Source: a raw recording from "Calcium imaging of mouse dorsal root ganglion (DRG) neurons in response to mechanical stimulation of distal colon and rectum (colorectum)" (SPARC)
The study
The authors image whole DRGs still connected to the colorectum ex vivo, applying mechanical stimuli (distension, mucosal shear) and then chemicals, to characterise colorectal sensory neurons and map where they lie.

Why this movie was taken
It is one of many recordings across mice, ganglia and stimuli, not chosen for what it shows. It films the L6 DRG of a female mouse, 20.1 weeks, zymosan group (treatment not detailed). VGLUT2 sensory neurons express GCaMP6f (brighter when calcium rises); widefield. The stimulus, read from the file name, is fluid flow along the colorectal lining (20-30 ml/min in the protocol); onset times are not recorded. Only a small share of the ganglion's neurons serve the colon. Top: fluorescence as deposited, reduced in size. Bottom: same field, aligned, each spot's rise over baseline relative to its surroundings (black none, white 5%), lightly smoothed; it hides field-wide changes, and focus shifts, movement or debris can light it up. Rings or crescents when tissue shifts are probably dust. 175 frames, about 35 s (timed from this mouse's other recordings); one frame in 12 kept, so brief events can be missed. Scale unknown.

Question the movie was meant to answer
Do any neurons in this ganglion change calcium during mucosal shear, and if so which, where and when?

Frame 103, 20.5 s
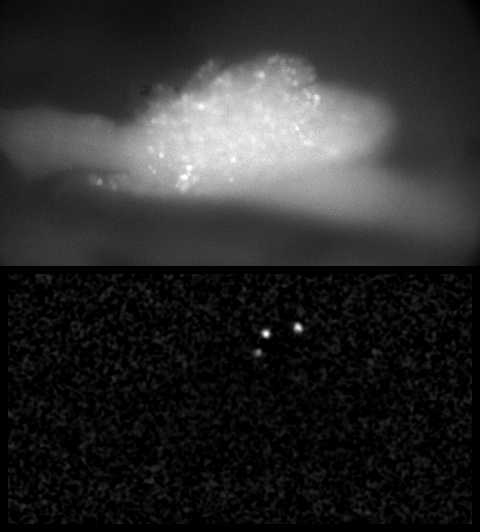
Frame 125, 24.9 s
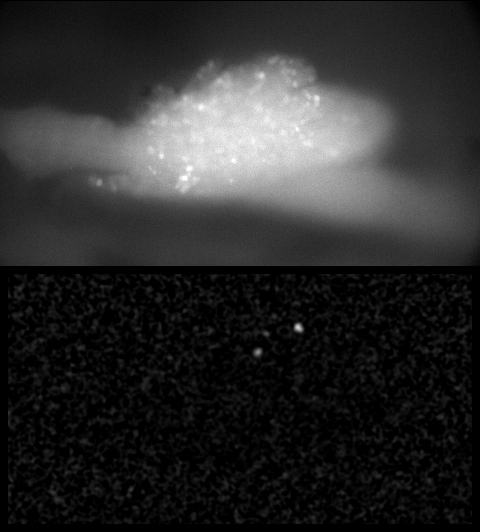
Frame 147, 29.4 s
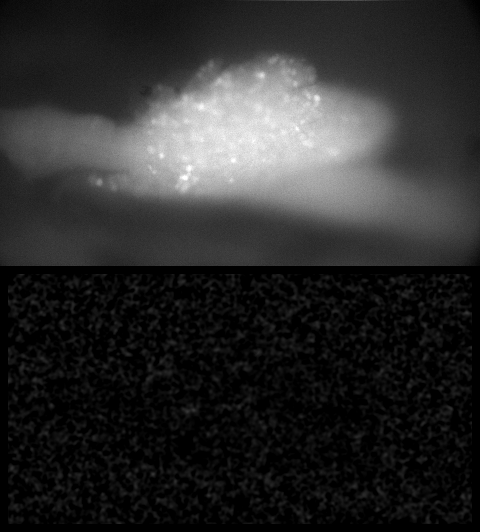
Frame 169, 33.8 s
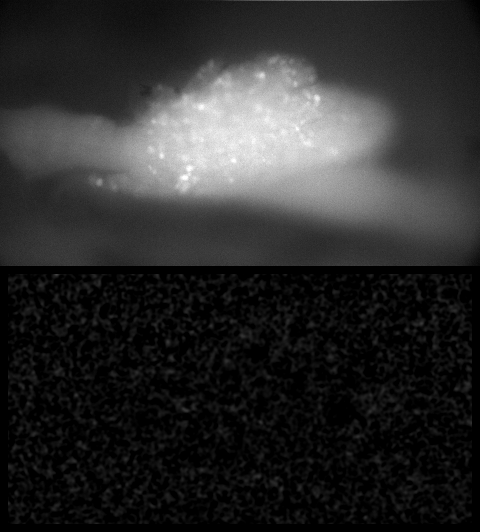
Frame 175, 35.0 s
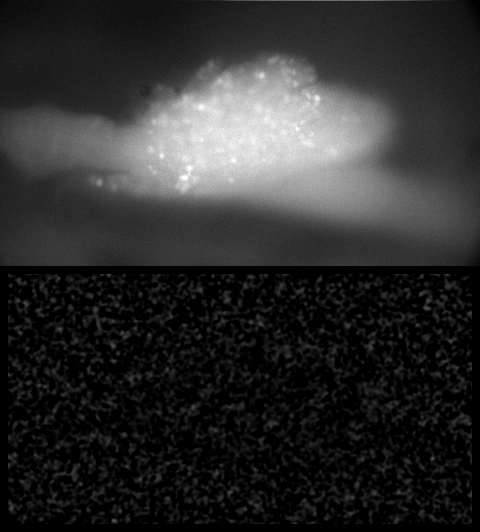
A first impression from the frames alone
The last active neurons lose their drive together just after the tissue stops pulsing. Seen: the edge and central somata are still clear at 27.0 s, dim at 28.0 s and lost in the background by 29.0-29.4 s. The weak third spot fades with them. The notes put the start of both falls at about 27.8 s, within 0.2-0.4 s of each other, and the last tissue excursion at 27.4 s. Earlier these two cells behaved differently, one steady and one fluctuating. Inference: independent adaptation would rarely end in both at once, so a shared peripheral drive, plausibly flow, was probably removed. This fall may be the best available internal marker of flow offset in a file with no stimulus times.

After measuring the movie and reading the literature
Two gut neurons fade when the tissue stops pulsing
Two of about six gut-sensing neurons that lit up during a recording of fluid flow through the mouse bowel were still active when the tissue stopped pulsing, and both then faded within about half a second of that moment, as expected if the stimulus had been turned off.

The stimulus itself was not recorded, so flow offset is inferred. In three of the four other shear movies no pair of cells falls at the end of motion.

In this ganglion six neurons brightened during the period of tissue motion. Three had begun to fade by 11-18 s. Two, the edge and central somata, rose with the first motion at 5.6 s and were still bright when the tissue stopped pulsing at about 27.5 s. Their signals then fell together, starting at 27.75 s and 27.85-28.05 s, agreeing to about one sample. A third, weak spot fades too but is no stronger than rim artefacts. The observation holds for two cells.

The fall is not optical. Field brightness and focus do not step, and none of 60 bright control spots shows the drop, while the same measure finds it at 7.6% and 4.7% in the two cells. Only 2 of 133 time shifts give as large a joint fall.

The best explanation is that the programmed stimulus was switched off. The motion window lasts about 22 s in all three shear files of this mouse, and the group's valves are program-controlled. The same two cells respond to distension, and after the last pressure step drops they fade after a similar delay and with the same time constants, 1.0 and 1.9 s. The three neurons that adapted mid-stimulus here faded with constants of 4-5 s. In another mouse, two cells fall at 32.6 and 32.8 s as motion ends at 32.6 s, though that match was found after looking.

Other measurements limit the claim. In a second plane of the same ganglion, cells fell at 23.6 and 25.7 s while pulsing continued to 27.4 s. In a third, the central cell fell slightly before motion ended, after a late second rise. Both central-cell falls were fast, so a fast fall alone does not prove that the stimulus ended. In a third mouse the active cells behaved differently from one another. The soma fall is therefore not a dependable flow-offset marker; tissue motion is better where it is readable. Whether shear, pressure or wall tension drives the cells is untested.

Neurons responding to both distension and shear, and the 1-2 s return of this indicator to baseline, are in Guo 2019, and captions in both papers suggest shear responses are plotted. What remains is a timing annotation for a file without stimulus times: an ordinary stimulus-off decay of low novelty.

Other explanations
1. Independent ends of firing that coincide by chance (about 0.1). For: responses often end before motion does, in 3 of 6 cells here and in Lyr2 and Lyr3. Against: 0.1-0.3 s agreement, 2 of 133 time shifts do as well, and alignment to last motion. 
2. Motion or focus artefact (about 0.02). For: motion stops just then. Against: the tissue returned to rest between pulses from 16 to 27 s with signal still up; fade takes 1-2 s; 0 of 60 control spots step up; mean and focus flat. 
3. The pulses are colon contractions or outlet flutter that ended by themselves, with no flow change (about 0.03 as a separate cause). Against: similar ~22 s windows in 3 of 3 files. Whether pressure or tension rather than shear drives the cells while flow is on is open (about even): both also respond to distension, but neither is phase-locked to the pulses (0.14% and 0.04%; controls' 90th percentile 0.20%).

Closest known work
Nearest: PMC6513768 (Guo 2019, opened). Same: preparation, stimuli, L6 muscular-mucosal cells (18.4%), a captioned shear response (Fig 3C), return to baseline in 1-2 s. Differs: passages read do not discuss joint offset or reading stimulus times from motion. 
PMC7991386 (opened): same group and method; no offset analysis in the passages read. 
PMC6288476 (passages opened): review; pelvic muscular/mucosal afferents respond to distension and mucosal distortion; no calcium offset data in those passages. 
PMC3791392 (not opened; abstract start only): stretch-activated rectal endings. 
Left as new: only the timing annotation of these files.

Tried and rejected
Focus or illumination drop: absent. Motion artefact: 0 of 60 control spots step up. Pulse-locking of somata: none above controls; pulses may be aliased at 5 samples per second. Edge cell in Lyr2/Lyr3: no response. Weak cell as firm evidence: not separable from rim artefacts; its identity with the second cell in Lyr2/Lyr3 is uncertain. Decay constant as proof of stimulus-off: rejected, since fast decays also occur mid-stimulus. Earlier correlation of the two cells (14-27 s): raw 0.02 but high-passed 0.36, so full independence is not shown. 

Processing: the lower panel's temporal smoothing and background subtraction could blur or localise a fall, so the raw panel was used. Keeping one frame in 12 limits timing to about 0.2 s and hides single spikes; it cannot create a 1-2 s fall. The depositors' alignment could leave residual shifts; controls argue against this. Not available: 60 fps raw data, valve logs.

